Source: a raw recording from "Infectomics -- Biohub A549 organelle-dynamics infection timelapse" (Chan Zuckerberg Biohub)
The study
Live A549 human lung adenocarcinoma cells carrying a fluorescent organelle reporter are imaged in 3D over time on Mantis, a combined label-free and light-sheet microscope, to follow organelles with and without Zika or dengue virus. With this marker, the record lists uninfected and dengue (MOI 5) fields, 12 each.

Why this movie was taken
It is one of the uninfected control fields (no virus or vehicle added), for comparison with infected wells. Nobody chose it for what it shows, and fields of one well may overlap. Top: light-sheet fluorescence, green = TOMM20 (mitochondria), gamma 0.7, a projection that may not span the cells' whole depth; bright parts can saturate. The listed viral sensor (magenta) shows only background in this well, so its cells appear to lack it. Bottom: label-free phase of the same field, one plane. 0.168 µm per pixel; 33 frames, 24.9 min apart, from 5 h to 18.3 h after the other wells were infected. Frames 5-6, 13 and 15 are empty in the archive and shown black. Bleaching, drift and focus are uncorrected.

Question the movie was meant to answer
Without virus, how do the mitochondrial network and the cells' shape, position and number behave over about 13 h, if they change at all?

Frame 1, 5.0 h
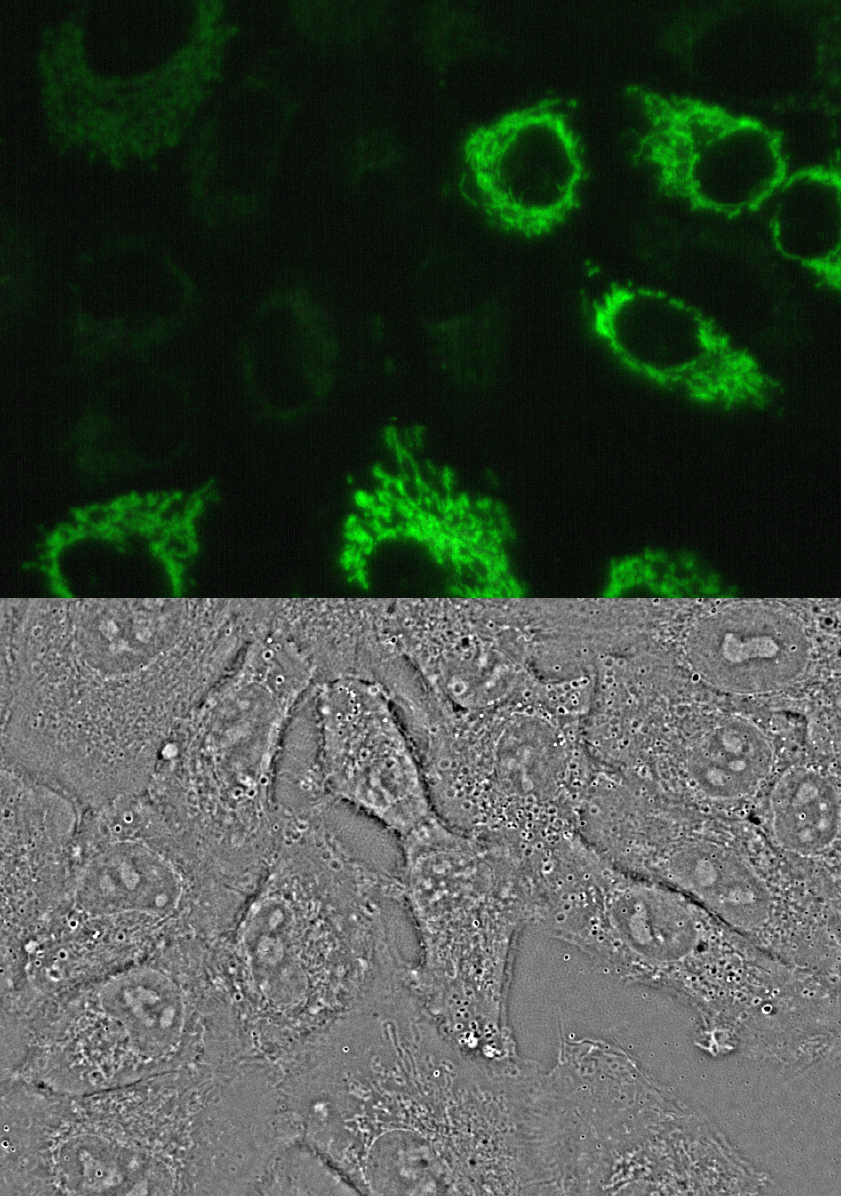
These are A549 cells, an epithelial-like human lung adenocarcinoma line, growing as an incomplete sheet and reported here by TOMM20, a receptor of the outer-membrane import complex that outlines every mitochondrion. Mitochondria normally form a dynamic network: fusion and fission remodel it, while motors carry it along microtubules that in many cells converge near the nucleus. With no virus added, the movie probes how much network, shape, position and number change on their own, the baseline for judging dengue-infected wells.

At 5 h the cells look healthy and in interphase: they lie flat, with smooth nuclei and distinct nucleoli, and none is rounded for division or blebbing. They touch along much of their borders but leave cell-free gaps into which they could spread. Mitochondria crowd around the nuclei, which exclude TOMM20. In the oval cell beside the large gap they pile up at the two nuclear poles, leaving only a thin rim along the sides; the large cell below has short, thick rods and longer tubules reaching outward. Neighbours with weak TOMM20 still have intact nuclei and granular cytoplasm, so the difference probably reflects uneven reporter expression, or mitochondria outside the imaged depth, rather than mitochondrial loss. The small round granules in many cells are probably lipid droplets or endolysosomes.

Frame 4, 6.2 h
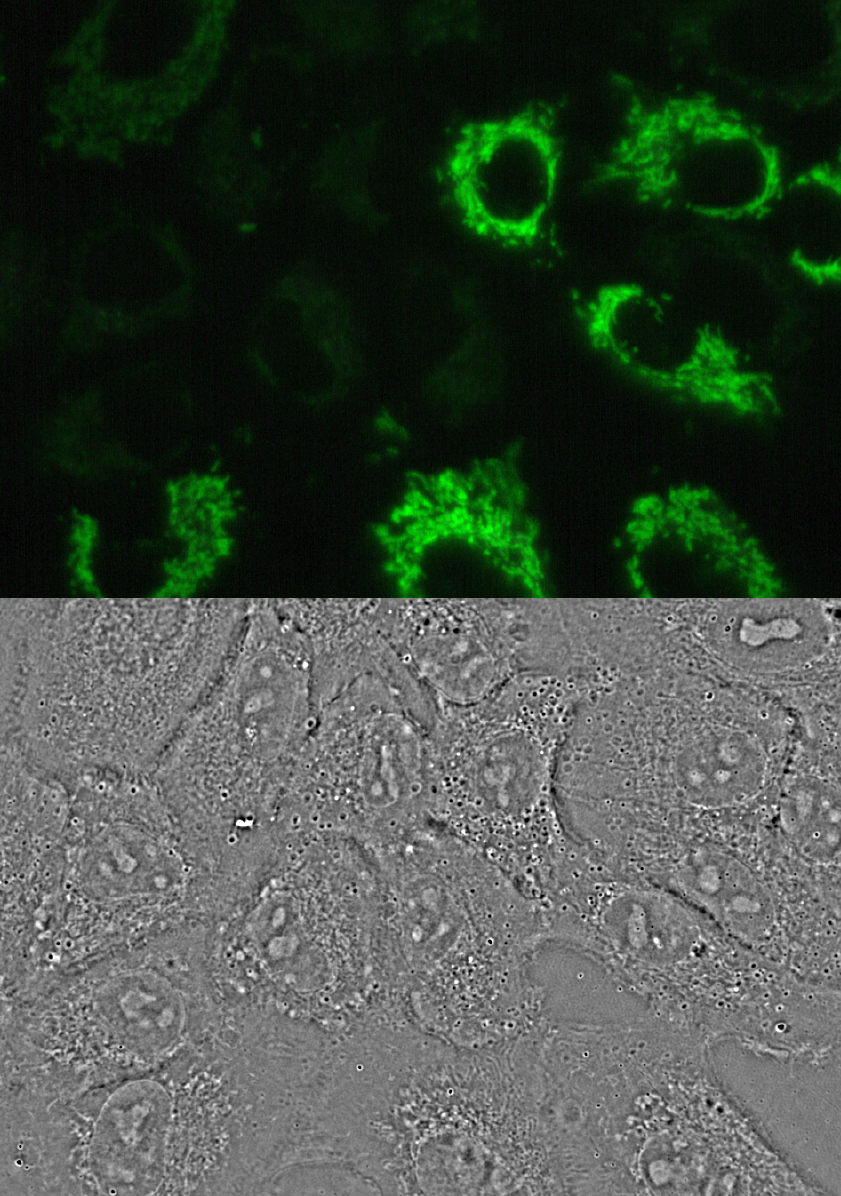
The cells are spreading into the free space, and the sheet closes most of its gaps in just over an hour. The two slender, raised cells in the middle flatten and widen, so the slits around them are nearly gone by 5.8 h. The large lower cells push thin, mitochondria-poor margins toward the oval cell, splitting the big gap into two smaller ones. This is probably actin-driven lamellipodial advance into open space. Neighbours shift in different directions, so stage drift alone cannot explain it.

No cell rounds, divides or dies yet, but the large TOMM20-weak cell in the upper left probably enters prophase. Its nucleus shows clear nucleoli until 5.8 h and only a fine granular texture at 6.2 h, while neighbours in the same plane keep their nucleoli; its mitochondria still border the nuclear area.

Mitochondria rearrange without losing their perinuclear bias. The large lower cell's long outward tubules give way to a denser crowd of short elements, though a small cluster lies far out toward its front at 6.2 h, probably carried there along microtubules. The lower-left cell's mitochondria now flank its nucleus instead of arching over it, and the oval cell's rim breaks on one side, though a shifted focal plane could contribute. Shorter profiles alone do not prove fission at this frame spacing.

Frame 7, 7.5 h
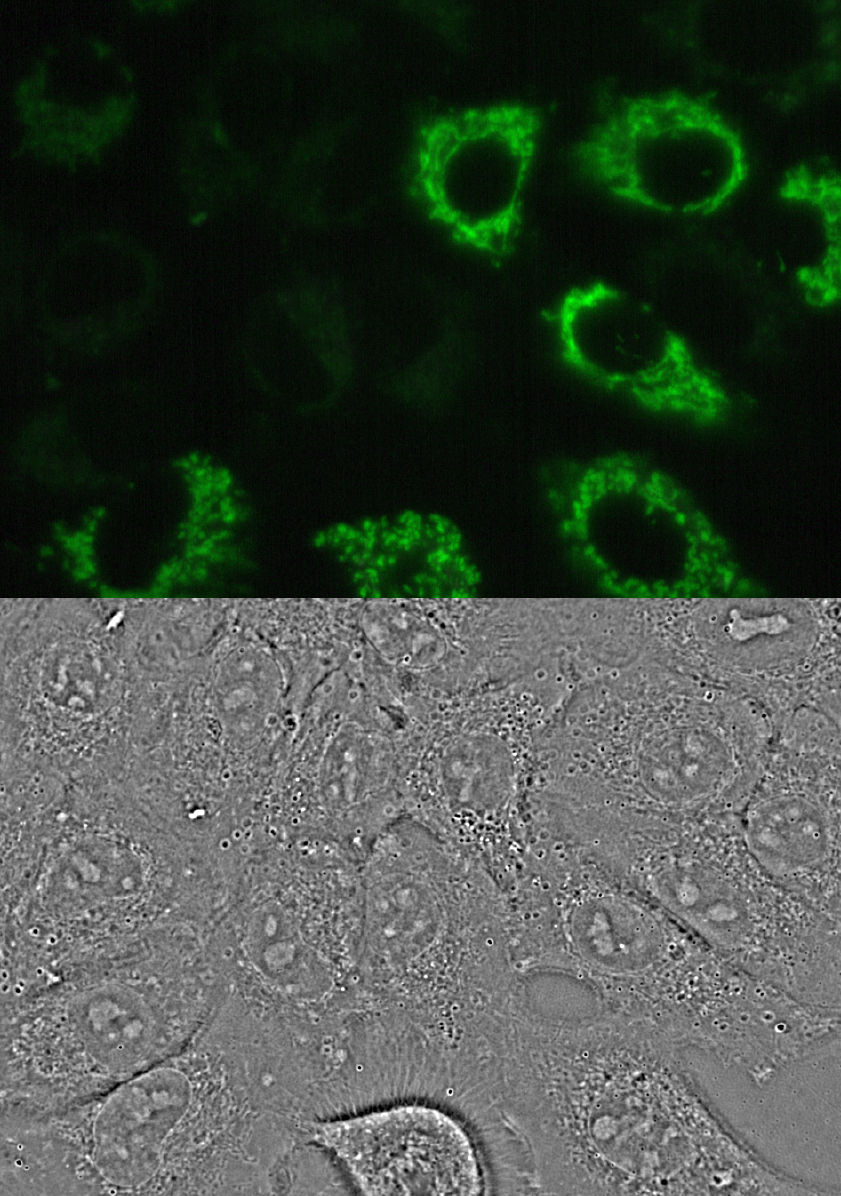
The uninfected cells are entering division. The upper-left cell most likely divided during the blank frames: a nucleus about 17 µm wide before, without nucleoli at 6.2 h, gives way at 7.5 h to one about 12–13 µm wide with several compact nucleoli and a small mitochondrial crescent. A faint second nucleus, and weak TOMM20 at the field edge beside it, probably belong to the sister.

The large lower cell abruptly retracts, reversing its earlier spreading. Its body is now compact and thick, with a sharply contrasting edge, and a fan of fine fibres marks the ground its margin held; these are probably retraction fibres still anchored at old adhesions. No interphase nucleus is visible, and short mitochondria spread through most of the body in view, which suggests mitotic rounding. No condensed chromosomes are seen, so actomyosin contraction during migration or early stress remains possible.

Its outlying mitochondrial cluster is gone. Mitotic cells commonly fragment mitochondria through Drp1 [PMC8595210], but the two flat neighbours on either side also show rounder mitochondria, so division of this cell alone cannot explain it; softer focus may contribute. The upper mitochondria-bright cells and the oval cell keep dense perinuclear networks with some threads.

The small gap below the oval cell shrinks to an oval hole.

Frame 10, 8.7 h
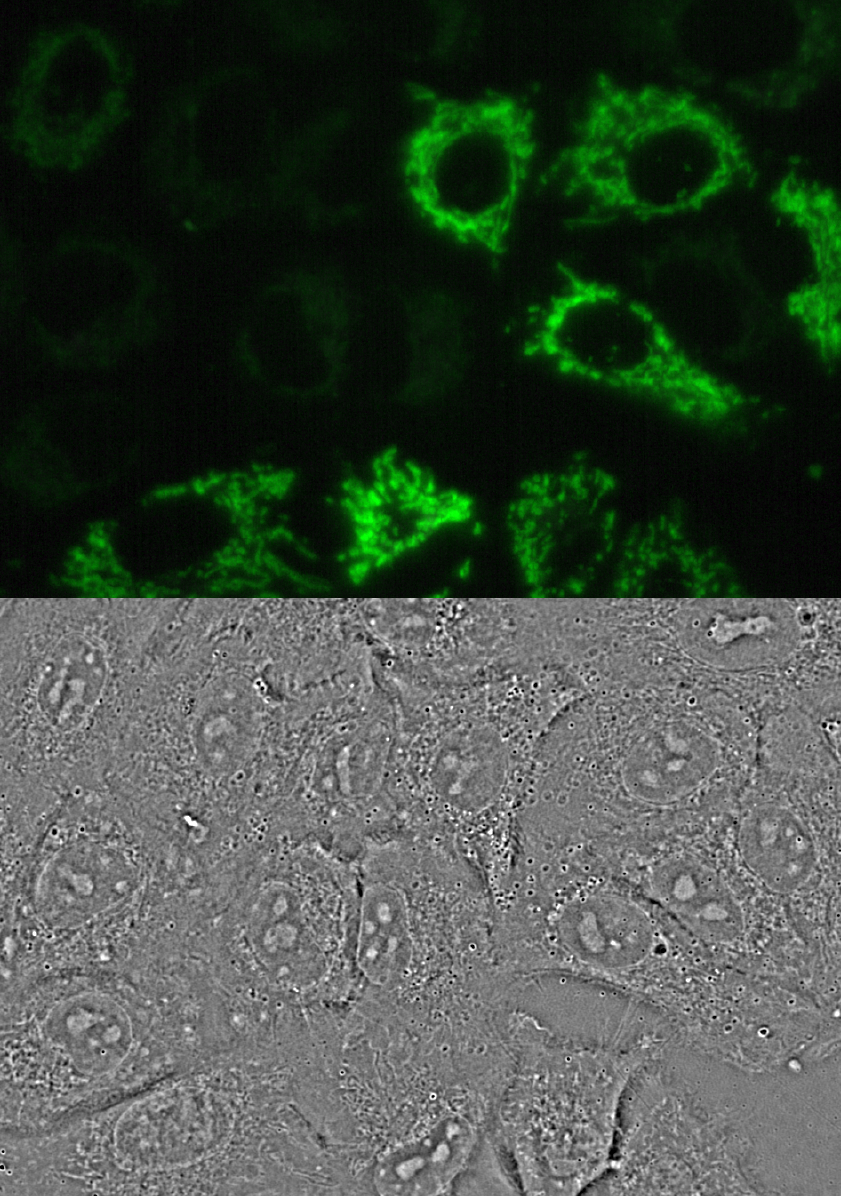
A second lower cell now rounds up and probably divides. Its nucleoli fade by 7.9 h; by 8.3 h its body is compact on retraction fibres, and short mitochondria fill most of the former nuclear area, as expected after nuclear-envelope breakdown. At 8.7 h two mitochondrial groups lie on either side of a sharp new border, probably daughters finishing cytokinesis. Chromosomes and furrow were not seen, so contraction beside an overlapping neighbour remains possible. Its rounder mitochondria at 7.5 h fit preparatory fission better than stress.

The cell that retracted first has most likely divided too. It is flat again by 7.9 h with a nucleus whose nucleoli are still blurred clumps, as when nucleoli reform after mitosis, and by 8.3 h they are large and sharp. Its sister would lie outside the field, so this cannot be proved. Its mitochondria crowd to one side of the nucleus.

The lower-left cell's nucleoli also break up at 8.3–8.7 h inside a still clear nuclear outline, probably prophase, while its mitochondria remain tubular around the nucleus.

As the second cell pulls in, the hole below the oval cell reopens. The upper cells keep their perinuclear networks; their changing thread sharpness is mostly focus.

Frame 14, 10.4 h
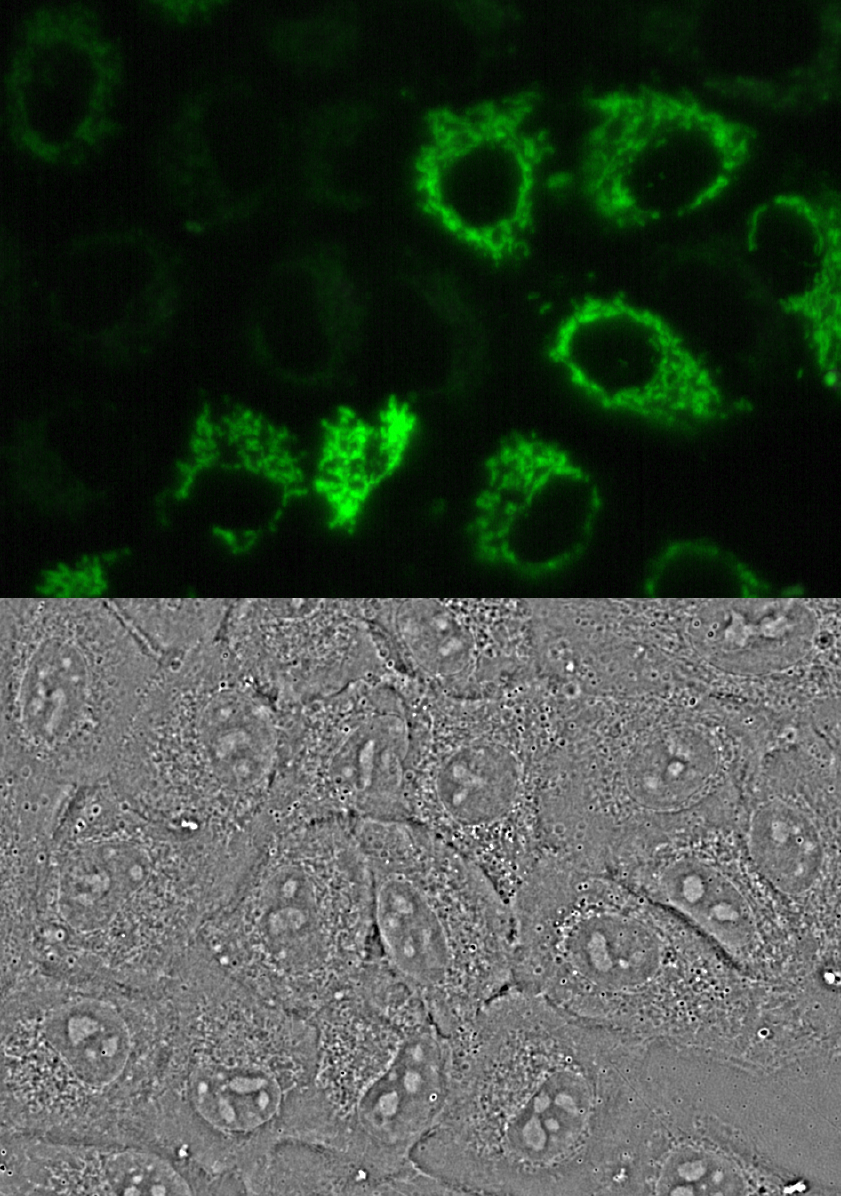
The uninfected cells are proliferating: one division is now confirmed and another runs from start to finish. The two mitochondrial groups that flanked the new border at 8.7 h each gain a nucleus by 9.2 h, so the second cell did divide. Its daughters respread, closing the hole below the oval cell by 9.6 h.

The lower-left cell rounds up on retraction fibres by 9.2 h, with short mitochondria dispersed through its body. By 9.6 h its mitochondria lie in two groups around reforming nuclei, and by 10.4 h two flat cells have nuclei with large nucleoli. Rounding and flattening each take under about 25 minutes, though chromosomes remain unseen.

A cell at the upper edge also pulls in on retraction fibres at 9.2 h and is flat again by 10.4 h. Too little of it lies in the field to tell division from contraction.

The daughters' mitochondria gather mostly on one side of the nucleus, with thin strands around it, probably as interphase microtubules and fusion return. The first cell to retract also keeps its mitochondria one-sided, now in two lobes, whereas the upper-left cell's network closes into a ring. The oval cell's long mitochondrial tail shortens; the upper bright cells' perinuclear networks persist.

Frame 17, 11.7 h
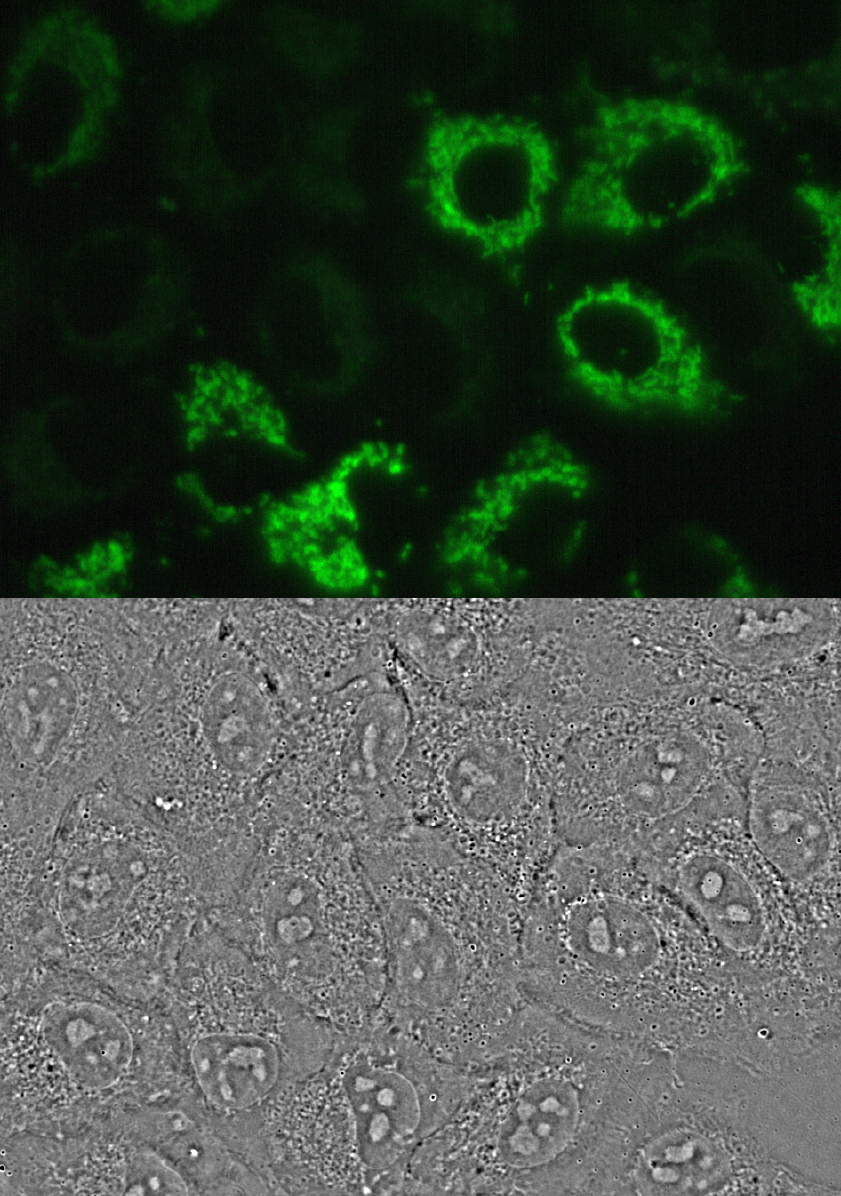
The uninfected sheet enters a quiet stretch: no cell rounds up, divides or dies, and every cell stays flat with clear nucleoli, as expected in interphase. The dark seams between the slender central cells fade, which probably reflects continued flattening and closer apposition.

The change is mostly mitochondrial positioning in the lower cells. In the mitochondria-bright cell, the two lobes join by 11.2 h into a mass that shifts several micrometres downward along the nucleus. By 11.7 h it fills the cytoplasm on one side and sends an arm over the nuclear top, as the nucleus itself turns more upright. Motor transport along microtubules and repositioning of the microtubule-organizing centre could both do this, probably helped by cell spreading.

The lower-right neighbour and the right-edge cell lose most of the thin rim on the far side of the nucleus, leaving one-sided crescents, though a shifted imaging depth could hide it. The lower networks look more beaded, but softer focus prevents calling this fission. The upper cells and the oval cell keep their perinuclear rings.

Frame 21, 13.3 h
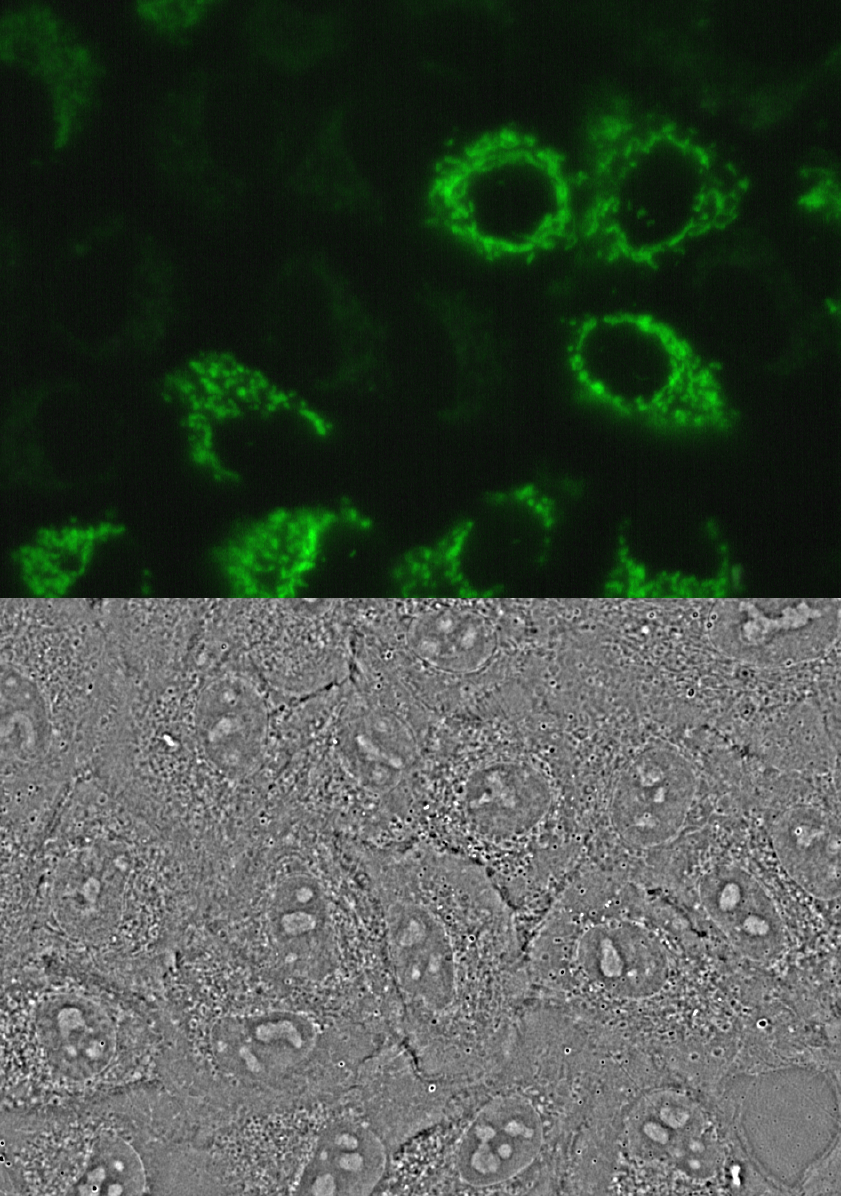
The sheet stays in interphase, with flat cells and clear nucleoli, but its lower row starts to migrate. From 12.1 to 13.3 h three nuclei, those of the lower-left sister at the bottom, the mitochondria-bright cell and its lower-right neighbour, each move about 7 µm to the left, while the oval cell and upper-left bright cell move 2–3 µm the other way. Drift cannot do this; coordinated crawling along remodelling junctions probably does. The two upper bright cells also draw together, their nuclei 31 µm apart at 11.7 h and 26 µm at 13.3 h.

Borders between the TOMM20-weak central cell and its upper and right neighbours sharpen from 12.1 h, and a slit opens where it meets the upper-left bright cell and the oval cell. So the closer apposition I inferred at 11.7 h did not last here; local contraction or junction remodelling probably pulls these margins back. In the lower right corner, spreading margins turn the open space into an enclosed, rounded hole.

In the upper lower-left daughter, the nucleus stretches lengthwise across the cell as its mitochondrial cap extends an arm along the nuclear top; its nucleoli turn by only about 10°, so this is mainly elongation. The upper-left bright cell's ring loses its downward tail and widens with its nucleus. The overall blur at 12.9 h is focus: threads are resolved again by 13.3 h.

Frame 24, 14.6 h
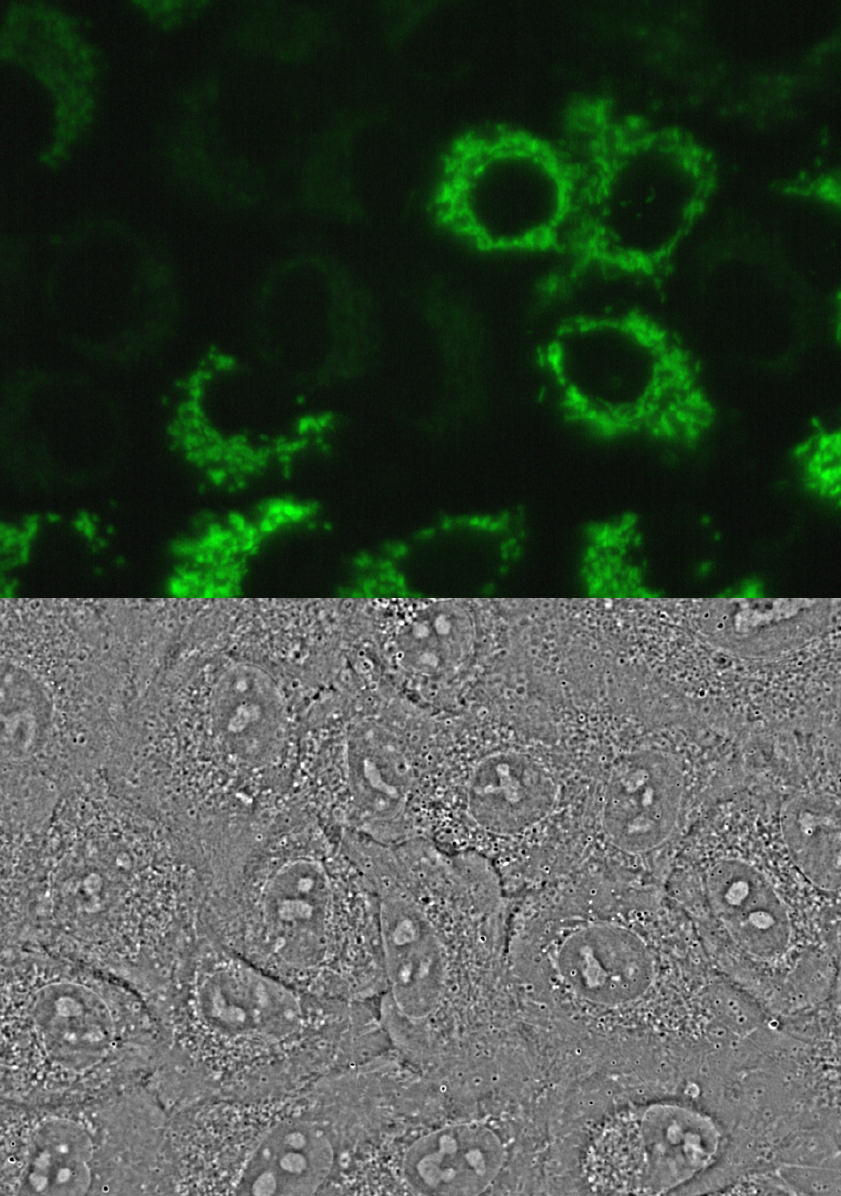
The sheet stays in interphase, with no division or death, but the nucleus of the upper lower-left daughter rotates. Between 13.3 and 14.6 h its large nucleolus passes from the top of the nucleus to its left side, and its smaller rod-shaped nucleolus swings round to the opposite side, a turn of about 150° counterclockwise, while most neighbouring nuclei turn by 20° or less. Its mitochondria go round in the same sense: the arm over the nuclear top breaks up by 13.7 h, leaving a cluster on the far side, and by 14.6 h the crescent lies left of and below the nucleus, which has also shifted upward. Nucleus and mitochondria probably turn together through the microtubules that link to both, though squeezing by the neighbour along the sharpening upper border could add torque.

The lower row keeps migrating, with three nuclei moving a further 8–10 µm to the left, and the two upper bright cells draw close enough for their mitochondrial networks to meet.

In the lower right corner, spreading margins seal the rounded hole by 14.6 h. The cell beside it becomes sharply edged, its mitochondria and granules crowded on one side of the nucleus. Clear nucleoli argue against mitosis so far; local contraction is likelier.

The lower-right neighbour's mitochondrial arc reappears at 14.6 h after breaking into clusters, so the thinning I described earlier was probably partly imaging depth. The oval cell's ring likewise breaks and returns.

